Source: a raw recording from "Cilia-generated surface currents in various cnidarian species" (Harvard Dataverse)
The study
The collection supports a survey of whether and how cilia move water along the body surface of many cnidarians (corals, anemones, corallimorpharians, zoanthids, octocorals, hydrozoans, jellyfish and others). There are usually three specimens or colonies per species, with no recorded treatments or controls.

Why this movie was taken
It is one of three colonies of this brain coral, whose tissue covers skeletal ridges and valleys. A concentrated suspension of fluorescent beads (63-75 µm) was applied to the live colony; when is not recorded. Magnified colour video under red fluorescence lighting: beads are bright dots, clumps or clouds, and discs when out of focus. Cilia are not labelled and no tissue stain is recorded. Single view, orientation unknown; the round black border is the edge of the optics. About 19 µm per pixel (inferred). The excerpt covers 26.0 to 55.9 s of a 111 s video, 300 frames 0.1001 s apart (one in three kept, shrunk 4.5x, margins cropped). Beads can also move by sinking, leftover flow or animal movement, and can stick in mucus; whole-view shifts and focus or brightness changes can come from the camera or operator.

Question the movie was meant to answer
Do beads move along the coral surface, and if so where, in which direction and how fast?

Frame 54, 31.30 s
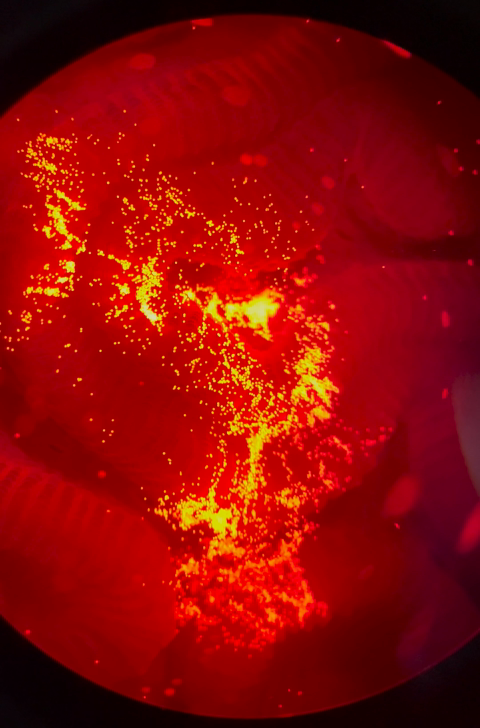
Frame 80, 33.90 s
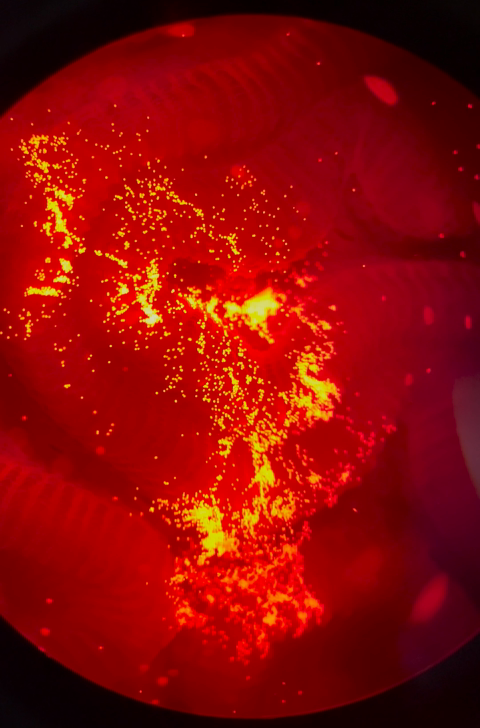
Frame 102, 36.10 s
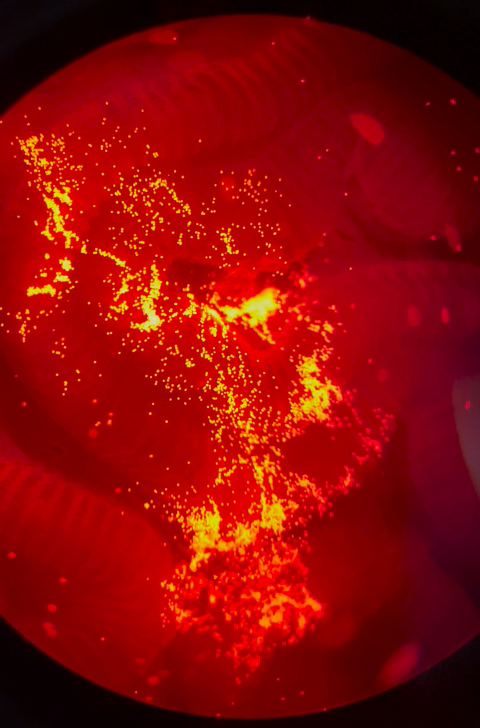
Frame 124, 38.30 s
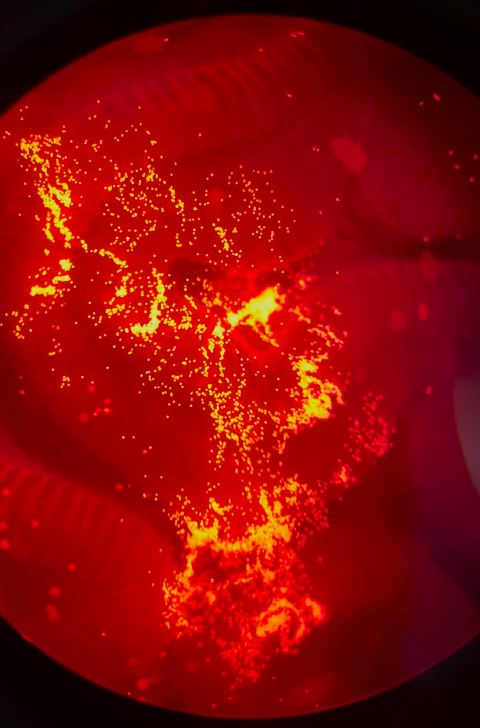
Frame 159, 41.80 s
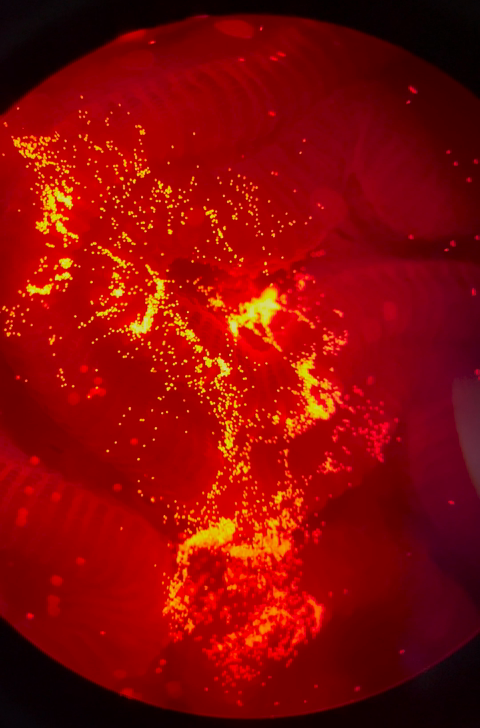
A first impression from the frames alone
Beads returning from the right rim appear to join a second column toward the furrow. The frames show beads reaching the rim, stalling, then moving inward. One small rim clump can be followed inward from about 41 to 56 s. By the last seconds it lies in a sparse, roughly vertical file that runs from the right-hand clump toward the right half of the furrow load. The notes record the reversal but not where the returning beads end up. Outward travel, reversal and a common line inside the rim would fit part of a ciliary recirculation cell or a convergence line (inference). Leftward drift of overlying water could also push the rim beads in, so the loop is not established.

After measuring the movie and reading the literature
Coral rim beads reverse; some head toward furrow
On one live brain coral, beads carried to the edge of a lobe turn round and creep back inward; some from the lower half of the edge reach a narrow file that drifts toward the furrow, while those from the upper half go back toward the clump they came from.

What is missing comes first: bead height, cilia arrest and a second circuit cannot be tested in this 30 s excerpt, so cause, layering and any closed loop stay inferred.

What is seen, at one rim of one colony, is that beads go out, turn and come back. Kymographs show it, and 29 tracks contain both legs. Outward travel typically peaks at 4-19 px/s; return is about 3 px/s, or 0.06 mm/s at the inferred scale.

The first reader asked where they go. Of 17 beads turning on the lower rim, 8 reached the file and 5 of those then moved clearly toward the furrow. All 9 turning on the upper rim went back toward the right-hand clump, and 3 between did neither before they were lost. Only 4 of the 8 had turned well out at the rim, and 2 of those then moved down. The small clump ends in the file; an earlier one passed on toward the furrow. The file itself drifts down, from about 1 to 3 px/s. Ten of 28 tracks traced back from it came from the right, three with a seen outward leg; most began inside it. Beads just left of it still move left, so it is a slowing line fed from the right rather than a two-sided convergence. With all tracks kept, computed paths from lower seeds reach the furrow in 12 of 12 runs, but middle seeds disagree.

Two-way traffic suggests layers. Opposite-moving neighbours make up 17% of close pairings at this rim and 32% at the upper ridge, against 0-1% in two controls. Colony 2 repeats this (12.7% vs 2.3%); colony 3 does not. Bead sharpness did not settle height.

Drift of overlying water remains a serious rival. A suspended bead crossed the lobe parallel to the returns but about four times faster, which near-wall shear could explain. The upper ridge disagrees by 82 degrees, with selection bias; the left site, with three water tracks, agrees with drift.

Could data handling produce it? Camera drift cannot, and one frame in three is enough at these speeds. But the view is a projection: opposite motion at one place may lie at different heights, slopes are foreshortened, and the excerpt cuts tracks off. Reversal tracks were chosen for reversing.

Reversals recur in both other colonies; the second file was not scored there. The nearest opened paper, on Porites, shows ciliary vortices with a cilia-arrest control. What is left as new is the lobe-edge turn-back and split destinations in Diploria, pending Bouderlique et al. 2022, which I could not open.

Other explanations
(1) Drift of overlying water alone (about 40% as main driver at this rim; overlaps the best account). For: suspended beads right of the rim are mostly leftward (68% focused, 83% blurred, some surface beads mixed in); one bead crosses the lobe (421,535)->(247,504), nearly parallel to the returns. Against: it moves at 10-17 px/s, rim returns at 1.3-4.6 (vx), so not in step; at the upper ridge returns head -52 deg and local water -134 deg (n=11 and 20), though the reversal filter biases that angle. Near-wall shear could explain the slowness. The other sites do not help: right-rim suspended set incoherent (resultant 0.14), lower-left 0.18, left only 3 tracks and within 16 deg of the returns, which favours drift.
(2) Mucus raft contracting (25% as contributor). For: clumps condense, neighbours move in parallel. Against: interleaved opposite motion. Not separately tested.
(3) Ciliary reversal over time (5%). Against: both directions coexist f50-300.
(4) Sinking down a slope (10%): slope and bead height unknown; not testable here.
(5) Camera drift or track swaps (<3% for the reversal itself): drift nil in two patches; six reversing tracks and further strips checked by eye.

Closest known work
NEAREST OPENED: PMC7200650 (opened, passages), Porites lutea seen side-on: cilia-driven near-tissue vortices 200-500 um across below parallel ambient flow, absent with cilia arrested. Same: two-way flow near ciliated coral tissue. Left as new: a lobe-edge turn-back in Diploria, with return legs of roughly 0.5-1.3 mm, seen from one view, and its split destinations; the cilia-arrest control is missing here.
PMC13111671 (opened, passages): source study; same beads and method, no rim turn-back or second file in what was read.
PMC13319206 (opened, passages): black corals, ciliary vortices, including counter-rotating ones between polyps.
Not opened, leads only: Bouderlique et al. 2022 (not found in the open search; by the source's citation appears to include Diploria), Shapiro et al. 2014, Lewis & Price. The first or last may already describe such lines.

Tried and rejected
The first pathlines left out outward-moving rim points, which biases them inward, so I reran them with all tracks. Seeds at y465-490 still reach y>535 in 12 of 12 frozen-field runs (4 seeds, 3 times). Seeds at y435-455 do not agree: they end at the rim, on the inner lobe, near the file or in the furrow, depending on seed and time. My earlier statement that all y435-490 seeds enter the file is withdrawn. Upper-seed endpoints also vary and do not all reach the clump at f80 and f160.
A simple opposite-sign count separated poorly (65 vs 39 pairs) and was replaced. The counterflow test failed in colony 3. Blur test inconclusive. The 'fast' list in a check mostly returned surface beads. Counterflow controls are faster or denser regions than the rim, so tracker error may differ.

